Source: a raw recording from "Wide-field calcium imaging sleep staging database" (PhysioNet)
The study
A collection of GCaMP recordings of 12 mice at 16.81 Hz, with each 10 s epoch scored by the authors as wake, NREM sleep, REM sleep or artefact.

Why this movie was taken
It is one recording of many in a sleep-staging collection, not chosen for what it shows; this minute was picked to hold a change of state if there was one. It shows mouse Ms7, live widefield calcium imaging of the whole dorsal cortex, as the authors processed it; single cells are not resolved. The authors' scores for successive 10 s epochs are awake, awake, awake, NREM, NREM, NREM, so the scored change is at 30 s. Single greyscale panel, front of the brain apparently up. Mid-grey is baseline, white +1.7%, black -1.7%; outside the brain is black. One contrast is used throughout, set for this movie alone. 504 frames cover 0 to 60 s (about 0.12 s apart), each the mean of 2 and enlarged 4-fold. Scale not recorded. The whole-brain mean appears to have been removed, so activity shared by the whole cortex is hidden and regions can look opposed. No stimulus is mentioned.

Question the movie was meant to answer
How is calcium activity distributed across the dorsal cortex over this minute, and does its pattern or timing differ between epochs scored as different states?

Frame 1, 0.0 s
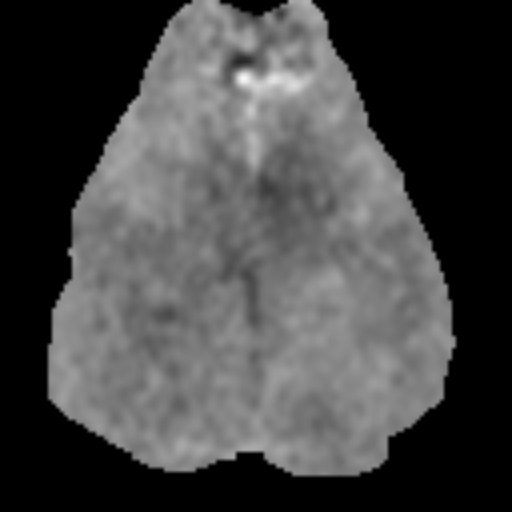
The dorsal cortex of mouse Ms7 is seen from above, both hemispheres meeting at the midline, with motor and frontal areas forward, somatosensory areas further back and to the sides, and visual and retrosplenial cortex at the rear. When neurons fire, calcium enters them and GCaMP brightens, so each pixel pools the spiking and synaptic drive of many cells and their processes. In other work, waking cortex shows desynchronised, area-specific activity tied to movement and arousal, whereas in NREM thalamocortical networks alternate between active and silent states, producing slow waves that often travel across the cortex. The recording asks whether such a reorganisation appears as scored wake gives way to NREM at 30 s. Removal of the whole-brain mean means that darkness here signifies less than average, not silence.

In this scored-awake epoch, activity is weakly differentiated: most cortex lies near baseline, while medial frontal-motor cortex is relatively low, more so in one hemisphere, and lateral cortex sits slightly higher. The strongest signal, a narrow band at the frontal pole continuing along the anterior midline, probably follows the venous sinuses, so blood volume or slight brain movement explains it better than neuronal firing. One frame cannot establish behavioural state.

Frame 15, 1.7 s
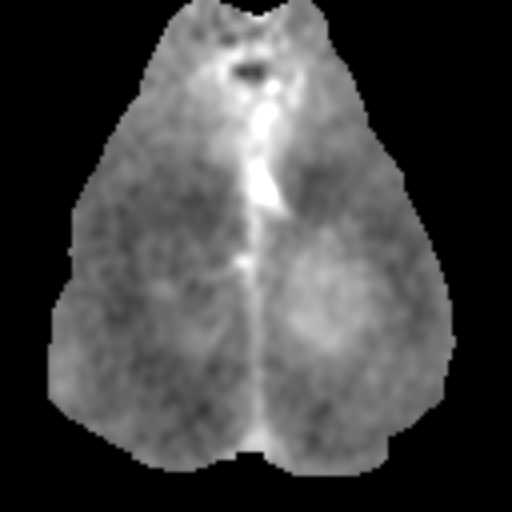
Between 1.4 and 1.7 s medial parietal cortex of one hemisphere fires briefly in the waking brain, and a midline vascular or movement signal follows it. The broad, soft-edged patch, around trunk/hindlimb somatosensory and association cortex, is faint at 1.2 s, about +0.4% at 1.4 s and about +0.9% by 1.6 s, with almost nothing at the mirror position opposite. Its shape and position away from vessels favour pooled neuronal firing. In other work, waking movements engage such areas, but no behaviour is shown here.

A sharp-edged streak then appears along almost the whole midline in a single step of about 0.1 s, with a thin vessel-like side branch. It follows the superior sagittal sinus rather than any cortical area, and a step that fast suits displacement of the vessels better than a slow change in blood volume or synchronous firing. Because the parietal patch is already clear before the streak, the patch cannot simply be a product of it; the mouse may have moved just after that activation. The relative darkening of motor and lateral cortex may partly reflect mean removal offsetting the bright midline, so it does not establish inhibition.

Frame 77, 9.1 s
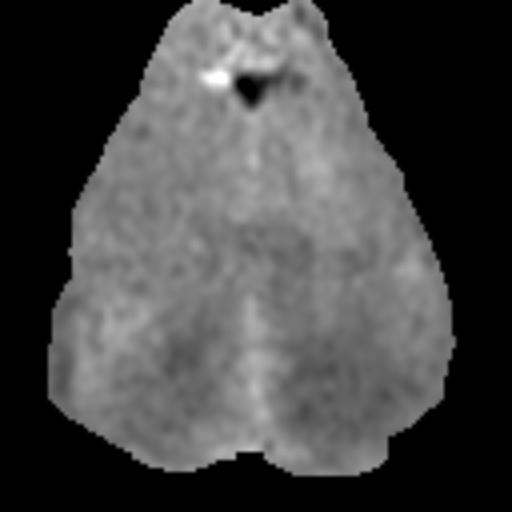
After the brief parietal activation, the awake cortex returns to weak regional differences until medial sensorimotor cortex falls below average in both hemispheres. The one-sided parietal patch has largely faded by 2.9 s, as expected if a short burst of firing ended and calcium was cleared, and only faint echoes follow near 3.4 and 4.8 s on the same side. At 6.8 s paired lows flank the midline over medial motor and sensorimotor cortex, spreading back to parietal cortex by 8.5 s. They could be a shared drop in firing, but they border bright draining veins, so blood absorption or displacement may shape them.

The sinus stays high through 8.5 s and has mostly faded by 9.1 s. My earlier "brief" shift was therefore too short: a sustained blood-volume change or brain displacement fits better. The frontal venous junction goes dark near 3, 4.8 and 9.1 s and is intensely bright from about 5.8 to 8.8 s, often with bright and dark edges side by side, while one posterolateral cortical margin turns from bright at 6.8 s to dark by 8.5 s. Both suggest that the brain moves under the skull, perhaps with changing blood volume.

By 9.1 s posterior parietal-visual cortex is modestly low in both hemispheres. Mean removal leaves its absolute level unknown, and no slow-wave sequence is evident.

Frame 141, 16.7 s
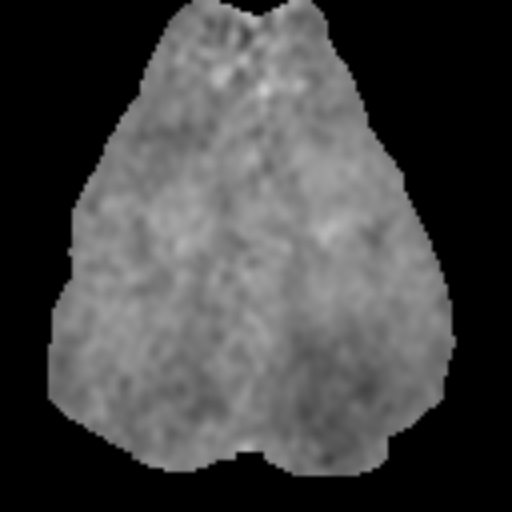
The motor cortex of both hemispheres becomes active in two pulses and then quiets, the clearest neuronal event so far. Broad paired patches over frontal-motor cortex rise modestly between 12.0 and 13.1 s and nearly disappear at 13.2 s. The second, stronger pulse starts at 13.5 s in anterolateral motor cortex, first and most strongly in one hemisphere (about +1.2%), involves both sides by 13.8 s, and reaches medial motor cortex at 14.0 to 14.3 s. It fades by 15.3 s, lingering in one hemisphere. The soft edges, near mirror symmetry and position away from the sinus favour pooled firing, probably coordinated through callosal and shared thalamic input, with neighbouring motor networks recruited in turn. In other work, such activation accompanies movement in waking mice, but frontal slow waves can look similar. With no behaviour shown, this scored-awake event cannot separate these.

The frontal venous junction is bright from about 9.3 to 12 s and then subsides, while the anterior midline turns from bright to dark by 13 s, again a vascular pattern. Posterior parietal-visual cortex is low in both hemispheres before the motor pulses begin and stays low mainly in one through 16.7 s, so mean removal during the bursts cannot alone explain it; a slow local neuronal or blood-volume difference could.

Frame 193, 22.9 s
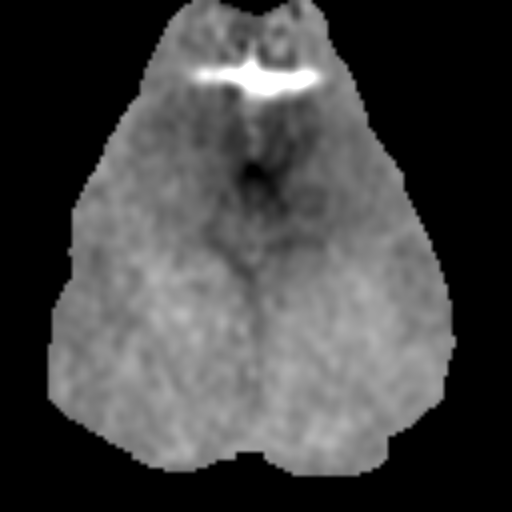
The cortex swings abruptly from a relatively active front and quiet parietal cortex to a quiet front and active rear while still scored awake. Frontal-motor cortex is raised first anterolaterally, with a band of lateral cortex, at 17.4 s and then medially at 17.9 s, repeating the lateral-to-medial order of the 14.2 s event; it fades by 18.3 s. From 19.5 to 20.3 s medial parietal cortex falls well below average on both sides, deeper in one hemisphere. Then, between 20.3 and 20.9 s, visual cortex rises first, medial somatosensory and parietal cortex follow, and motor cortex drops on both sides. The parietal high is largely gone by 21.3 s but returns weakly by 22.2 s.

Paired, soft-edged patches suggest coordinated changes in firing, although mean removal can exaggerate the opposition. A reversal within about 0.6 s is as fast as a slow wave, and in other work slow waves also occur in resting wakefulness (PMC5401891), so drowsiness or local slow waves are possible as well as a change in arousal or behaviour. The early rise of visual cortex argues against a simple front-to-rear sweep.

From 22.2 to 22.9 s the frontal venous junction flares as the anterior midline and its branches turn dark. This branching follows draining veins, favouring blood-volume change or displacement and probably contaminating nearby motor cortex.

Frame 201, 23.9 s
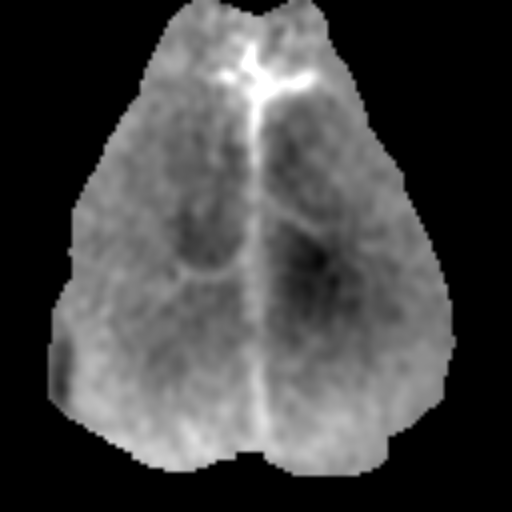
The waking brain probably shifts slightly against the skull, with blood volume perhaps changing too, while medial somatosensory-parietal cortex falls below average. The superior sagittal sinus is dark behind its frontal end at 23.0 s, brightens piecemeal from 23.3 s and is bright along its length by 23.7 s, with curved tributary veins on both sides. Such a fast reversal favours displacement over blood-volume change alone, as does the dark strip that emerges over the same half second at one posterolateral cortical margin.

The anterior midline low weakens as new lows deepen further back from 23.5 s, much more strongly in one hemisphere. Their breadth allows a real drop in firing, but their timing and borders along the veins make motion or blood absorption at least as likely. The small bright sinus could hardly produce such local lows through mean removal. A single asymmetric, vein-bounded event is poor evidence for a slow wave or early NREM.

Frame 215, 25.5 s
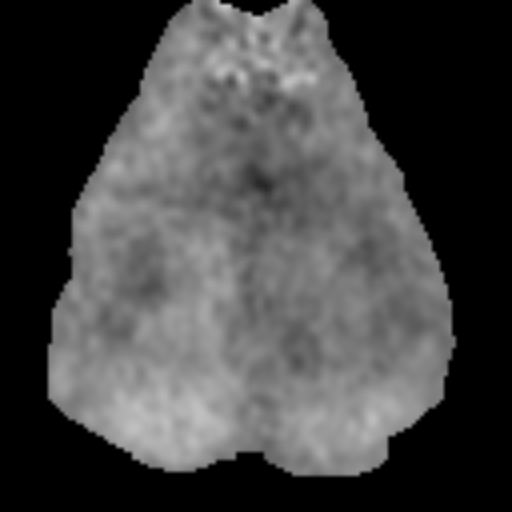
The waking cortex settles back toward weak regional differences as the vascular disturbance ends, and the parietal low partly separates from it. The dark strip at the posterolateral margin is gone by 24.5 s, yet the one-sided parietal low is still strong. By 24.9 s, as the veins lose contrast, the low is broader, crosses their former borders and has a weaker partner in the other hemisphere. I therefore give a real, bilateral drop in firing more weight than at 23.9 s, although a slower blood-volume change could also outlast the displacement.

The low then breaks up: by 25.3 to 25.5 s medial parietal cortex has largely recovered, leaving faint paired lows in lateral somatosensory cortex. This might be an outward-moving quiet phase, but separate regional recoveries would look similar. The sinus signal fades mainly between 24.7 and 25.3 s, and midline frontal-motor cortex becomes mildly low, while visual cortex stays slightly high. A single fading low, without repetition, does not show NREM slow waves.

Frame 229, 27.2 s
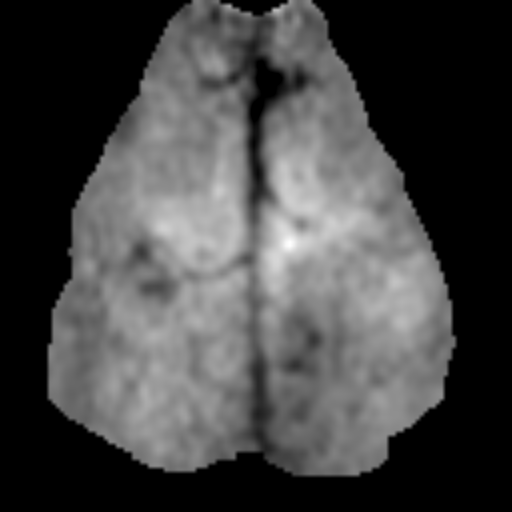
Medial sensorimotor cortex becomes active in both hemispheres, probably through a rapid rise in firing on top of a new venous disturbance. A weak high across adjoining somatosensory cortex is present by 26.1 s; between 27.0 and 27.2 s it strengthens abruptly near the midline, reaching forward into motor cortex. Its bilateral breadth favours pooled neuronal activity, and a small dark sinus could not create so local a high through mean removal. However, one patch ends along a curved tributary vein, so movement or blood absorption may shape it.

The superior sagittal sinus darkens first at its anterior end by 25.8 s, then along its length by 26.6 s. More absorbing blood could do this, while the junction's weakening at 27.0 s and return at 27.2 s suggests added displacement.

One lateral somatosensory low persists beside a vein while its opposite partner disappears, weakening my earlier idea of an outward-moving quiet phase. No repeated slow waves are evident in this still-awake epoch.

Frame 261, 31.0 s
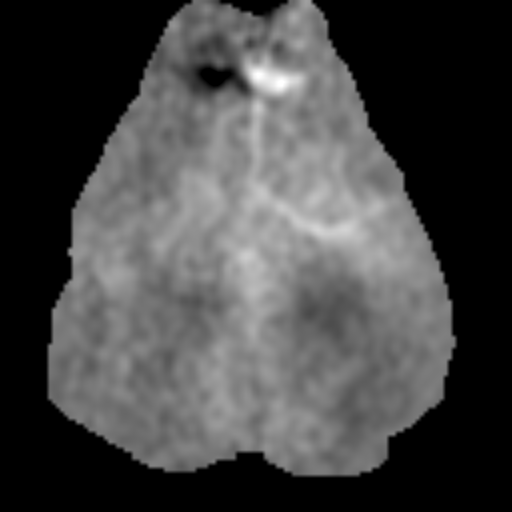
Broad activity moves from medial sensorimotor and parietal cortex into motor cortex, then abruptly hands over from the front to the rear of both hemispheres just before the scored change to NREM. Medial sensorimotor and parietal cortex is high by 28.0 s, more in one hemisphere. Frontal-motor cortex joins on both sides between 28.3 and 28.5 s and stays high to 29.1 s, while medial sensorimotor cortex remains active. By 29.3 s the anterolateral and lateral motor areas have dropped from about +0.6% to -0.3% as parietal and visual cortex rises in the same instant; parietal cortex peaks near 29.5 s and regional differences are nearly gone by 30.4 s.

A slow wave could recruit and silence networks this way as cortex drifts toward sleep. But the first spread runs forward, the switch at 29.2 to 29.3 s shows no resolvable travel, and mean removal would make the two regions flip together. The reversal at 20.3 to 20.9 s, well inside scored wake, was comparably fast, so speed alone does not mark sleep.

The sinus is darkest during this event and thinly bright by 31.0 s. My earlier notes overlooked that subtracting a shared cortical rise would darken vessels lacking GCaMP, so blood or movement need not explain all of it; the adjoining bright and dark junction still suggests displacement. New paired parietal lows, deeper on one side, may be a quiet phase, but these first NREM-scored moments show no repeating rhythm.

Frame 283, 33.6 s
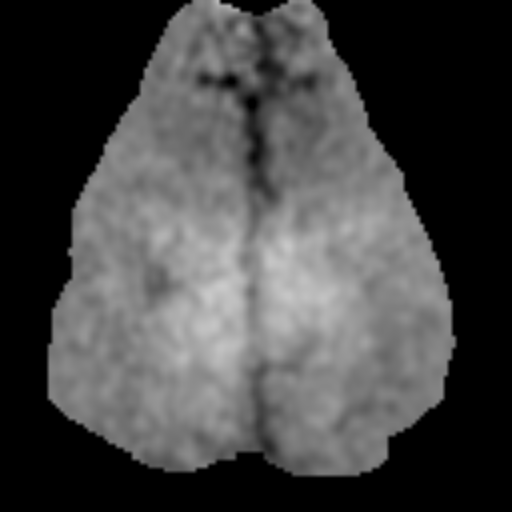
The cortex first flickers between motor and visual activity, then repeats the front-to-rear handover, now within scored NREM. Paired parietal lows, deeper in one hemisphere, persist from 31.1 to about 32.2 s. Over them, frontal-motor cortex dips at 31.6 to 31.7 s and again at 32.1 to 32.2 s, each time as visual cortex rises, and medial motor cortex is high in between at 31.9 s and after at 32.3 to 32.5 s, so motor networks change phase about every half second. By 33.2 to 33.4 s frontal-motor and medial sensorimotor cortex is high on both sides while visual cortex is low; by 33.6 s anterolateral motor cortex has dropped and medial parietal cortex is high.

This recurs about 4 s after the similar switch at 29.1 to 29.3 s. Neurons may be recruited successively through corticocortical and thalamic connections, but the swap takes only about 0.2 s with front and rear changing together, so regional alternation fits as well as a backward-travelling slow wave. Two events are not yet a rhythm.

The sinus goes from bright to dark between 31.8 and 32.8 s, and by 33.2 s both arms of the frontal junction are dark. That suits subtraction of a shared cortical rise, and the earlier brightness a shared quiet phase, although blood volume could contribute. At 23.9 s I therefore favoured displacement too strongly: a shared fall in firing could also brighten the sinus quickly.

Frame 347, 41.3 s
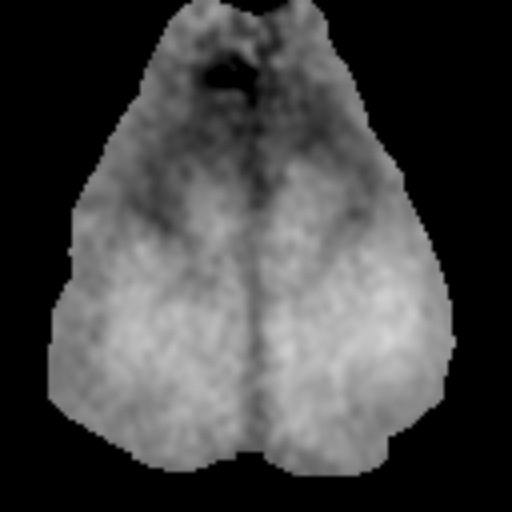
The cortex, now in scored NREM, enters three times a state in which anterolateral frontal-motor cortex is low while medial sensorimotor and parietal cortex is high, broadly in both hemispheres. After brief frontal highs at 33.9 and 34.4 s, the pattern holds from 35.9 to 36.9 s and collapses by 37.1 s, returns from 38.3 to 39.4 s, and, after near-uniform cortex at 40.0 s, returns most strongly up to 41.3 s. Visual cortex stays near baseline in the first two bouts and joins the active rear only by 41.3 s.

The recurring border suggests regional networks entering active and silent phases at different times, as in NREM slow waves known from other work. Mean removal means the front could be truly silent or just left behind by a rising rear. The second bout shows a direction: medial motor and sensorimotor cortex is high at 38.3 s, and by 38.7 s medial motor cortex has fallen while parietal cortex has risen to about +0.9%, a backward shift within about 0.4 s. Medial motor cortex rejoins the active rear at 41.3 s, so it is not tied to the anterolateral networks.

The venous junction stays dark throughout, but mainly on one side from about 38.3 s. Uniform subtraction, which I favoured at 33.6 s, cannot alone explain that; local blood volume or displacement probably contributes.

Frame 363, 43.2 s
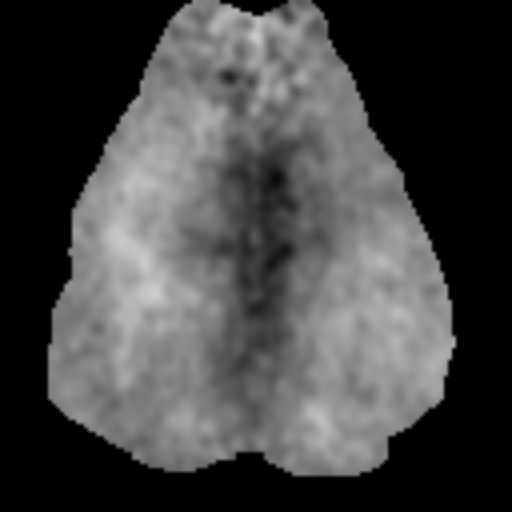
The quiet phase in frontal-motor cortex, now within scored NREM, moves backward and toward the midline in both hemispheres. Until 42.2 s the established pattern largely holds, with anterolateral motor cortex low and medial sensorimotor cortex high. Medial motor cortex then loses its high by 42.6 s and medial sensorimotor cortex follows by 42.8 s. The anterolateral areas recover first in one hemisphere while motor cortex opposite is still deeply low at 43.1 s; by 43.2 s both have recovered, and the low runs beside the midline from motor toward retrosplenial cortex.

This holding of one pattern followed by a subsecond, ordered shift fits a travelling NREM slow wave, probably as neighbouring networks fall silent in turn while the front resumes firing. Separately timed regional changes remain possible, and mean removal exaggerates the contrast.

The low extends well beyond the sinus, which is no darker than adjoining cortex, so a vascular signal alone is unlikely. The venous junction's dark patch shrinks meanwhile, perhaps through changing blood volume or baseline subtraction.

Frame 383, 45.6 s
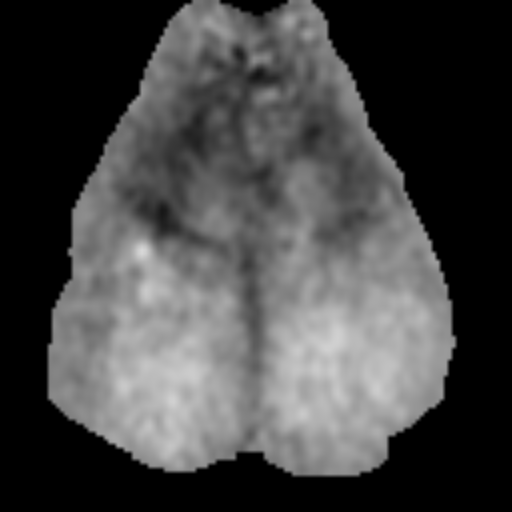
The sleeping cortex now alternates repeatedly between a quiet front with an active rear and near-balanced activity. Anterolateral frontal-motor cortex is low on both sides at 43.5 s, recovers by 43.9 s, falls again by 44.3 s, largely recovers at 44.5 to 44.7 s, then is low at 45.2 s and, after a brief partial recovery, deepest at 45.6 s. Posterior cortex is high during each low. Lows returning at uneven intervals of about 0.7 to 1 s suit NREM slow activity, in which thalamocortical networks probably enter silent and active states together, but they are too few and irregular to call a fixed rhythm.

Medial motor cortex stays relatively high at 44.7 s and less so by 45.6 s, so neighbouring motor networks do not switch as one. The midline low of 43.2 s gives way within 0.3 s to a frontal low rather than sweeping across the rear. My travelling-wave reading was therefore too firm; regional alternation fits equally well.

The sinus and curved tributaries stay dark, probably because shared activity is subtracted from unlabelled vessels, and they may sharpen the front-rear border.

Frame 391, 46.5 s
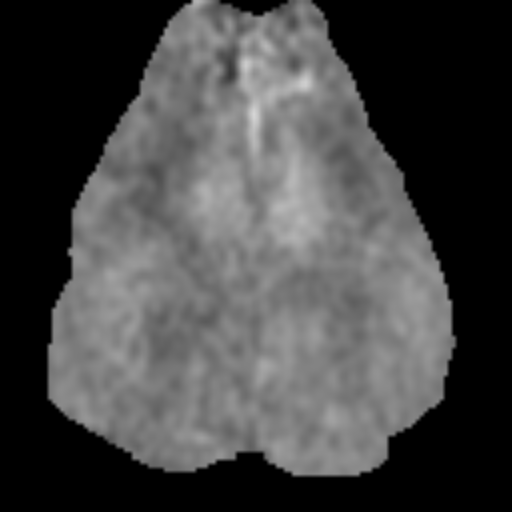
The sleeping cortex ends its strong front-rear alternation and, after a near-balanced pause, medial motor cortex becomes active in both hemispheres. The frontal low peaks at 45.7 to 45.8 s and has nearly lifted by 46.0 s as the posterior high collapses. That high fades first medially, lingering in lateral cortex through 46.2 s, so posterior networks probably leave their active phase at different times. Together these changes suit the end of one NREM slow-wave cycle, although mean removal couples the two regions' signals.

Only a weak anterolateral motor low returns at 46.4 s, so the alternation does not continue at full strength. Paired medial motor highs are clear by 46.5 s, beside still-low anterolateral cortex and faint parietal lows, again suggesting separate motor networks.

The posterior sinus loses its darkness with the posterior high, as expected if shared activity falls. The anterior sinus alone then brightens, which uniform subtraction cannot explain; local blood volume or displacement probably contributes.

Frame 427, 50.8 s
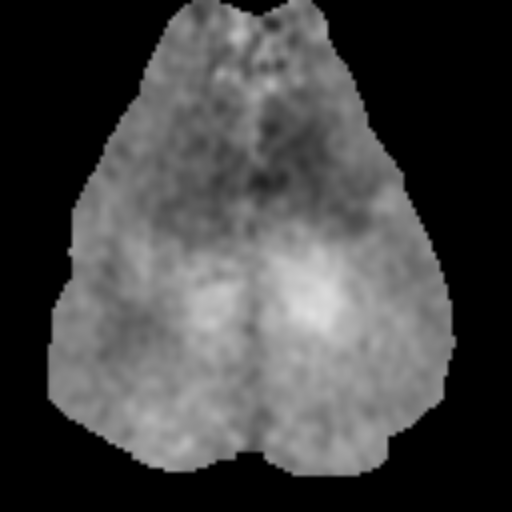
The sleeping cortex passes activity from motor to somatosensory and parietal areas, then swings through a parietal quiet phase to a quiet front and active rear. Frontal-motor cortex is high by 47.2 to 47.5 s on both sides while medial parietal cortex is low. Medial sensorimotor cortex then rises sharply at 47.8 to 48.0 s, lateral somatosensory cortex by 48.4 s and parietal cortex by 48.8 s. Motor cortex flares again at 48.1 to 48.2 s, mainly in one hemisphere, so this is at least two overlapping recruitments, not a single sweep. Meanwhile retrosplenial cortex beside the midline stays low until about 49 s, as a band wider than the sinus, so it does not share the activation.

This backward and outward order renews some support for travelling NREM slow waves. After near-balance around 49.5 to 50.1 s, medial parietal cortex falls on both sides at 50.2 to 50.5 s, then rises as motor cortex drops by 50.8 s, both more strongly in the same hemisphere. Unlike at 41 to 46 s, medial motor cortex now joins the frontal low, so the networks falling quiet together probably vary between cycles.

At 49.4 s the venous junction stays very dark while the posterior sinus has lost contrast, so local blood volume or displacement probably adds to any subtraction of shared activity.

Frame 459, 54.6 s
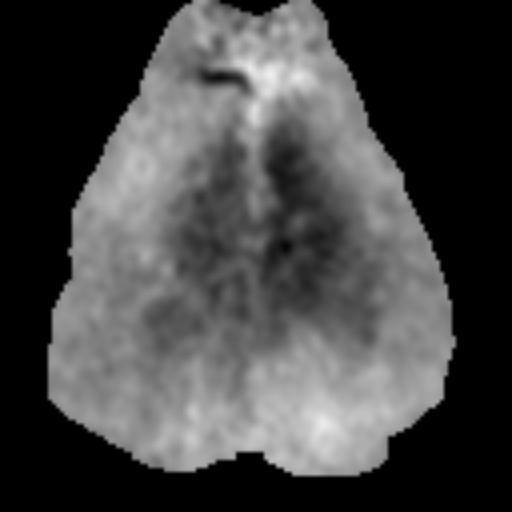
The sleeping cortex enters its strongest front-rear opposition so far, which begins in visual cortex, and a second frontal quiet phase then spreads backward toward medial parietal cortex. After near-balance at 51.4 s, visual cortex rises on both sides at 51.7 s, to about +1.3% by 51.8 s, as frontal-motor cortex falls to about -1.1%; parietal cortex joins the active rear only by 51.9 to 52.0 s. By 52.7 s the high is again concentrated in visual cortex. The active phase therefore spreads forward from visual to parietal cortex, opposite to the backward shifts seen earlier, so waves probably differ in where they start. In other work, mouse slow waves also run in both directions (PMC5401891).

The opposition only partly relaxes by 53.3 s, then the frontal low deepens again, more in one hemisphere, from 53.9 to 54.5 s. Within about 0.2 s, by 54.6 s, anterolateral motor cortex has recovered and the low covers medial motor and sensorimotor areas as far as parietal cortex, sparing visual cortex. This repeats the medial, backward shift of 43.2 s, so a travelling NREM slow wave, with neighbouring networks probably falling silent in turn, now looks likelier than at 45.6 s.

The anterior sinus brightens beside these lows, perhaps from subtracting a shared fall in activity. The junction's opposite bright and dark arms need local blood volume or displacement too.

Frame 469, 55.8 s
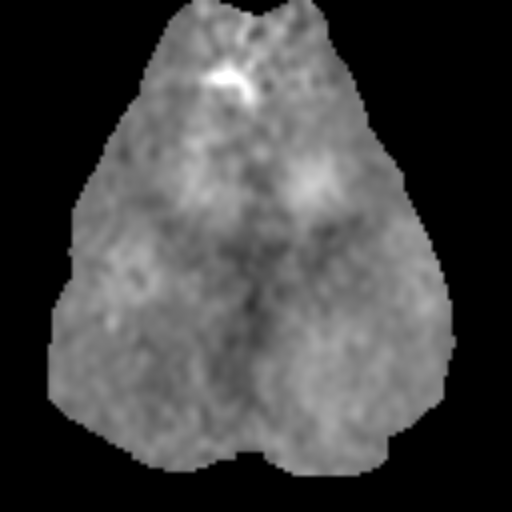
The sleeping cortex resumes activity from front to back, so the quiet phase retreats from motor toward medial parietal and retrosplenial cortex, supporting a backward-travelling NREM slow wave. Medial motor cortex recovers between 54.6 and 55.2 s, earlier in one hemisphere, and by 55.5 s is mildly high on both sides with the low confined behind it. Neighbouring networks probably re-enter their active phase in turn through corticocortical and thalamic input.

The parietal low then deepens at 55.6 s, with a sharp front edge crossing both hemispheres, before shrinking toward the retrosplenial midline by 55.8 s as paired medial motor highs strengthen. That re-deepening may be a second quiet phase rather than the same one continuing. Retrosplenial cortex is low mainly in one hemisphere from 54.8 s, and visual cortex dips slightly there while staying high opposite, so the quiet phase reaches far back on one side but does not sweep the whole cortex.

One arm of the venous junction flips from dark at 55.2 s to intensely bright by 55.8 s while the anterior sinus fades, so local blood volume or displacement, not shared subtraction alone, drives it.

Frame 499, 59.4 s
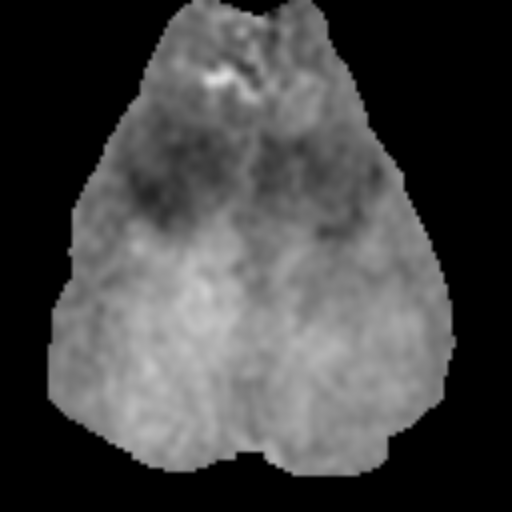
The sleeping cortex shows a one-sided parietal activation and then another front-rear reversal, ending in a deep bilateral quiet phase of frontal-motor cortex with an active rear. At 56.4 s the low is again broad over medial parietal cortex and reaches forward along the midline into motor cortex, while anterolateral motor areas are high. My simple retreat at 55.8 s was therefore too tidy; a second quiet phase is likelier. Frontal-motor cortex is high at 57.6 s. Between 58.3 and 58.7 s a soft-edged patch of medial parietal cortex rises to about +1% in one hemisphere with no counterpart opposite, in nearly the same place as the waking patch of 1.6 s, so this local network probably fires alone in both scored states. Frontal-motor cortex is then low on both sides at 58.8 s, relaxes for a moment and deepens from 59.1 s. By 59.4 s the most anterior cortex has partly recovered, clearest in one hemisphere, as the rest of the rear is high. Networks probably fall silent and resume in turn, again favouring backward travel.

Across this minute, front-rear swings are largest after 40 s; in the first NREM epoch they are no larger than in the last wake epoch. Mean removal hides any cortex-wide slow wave.

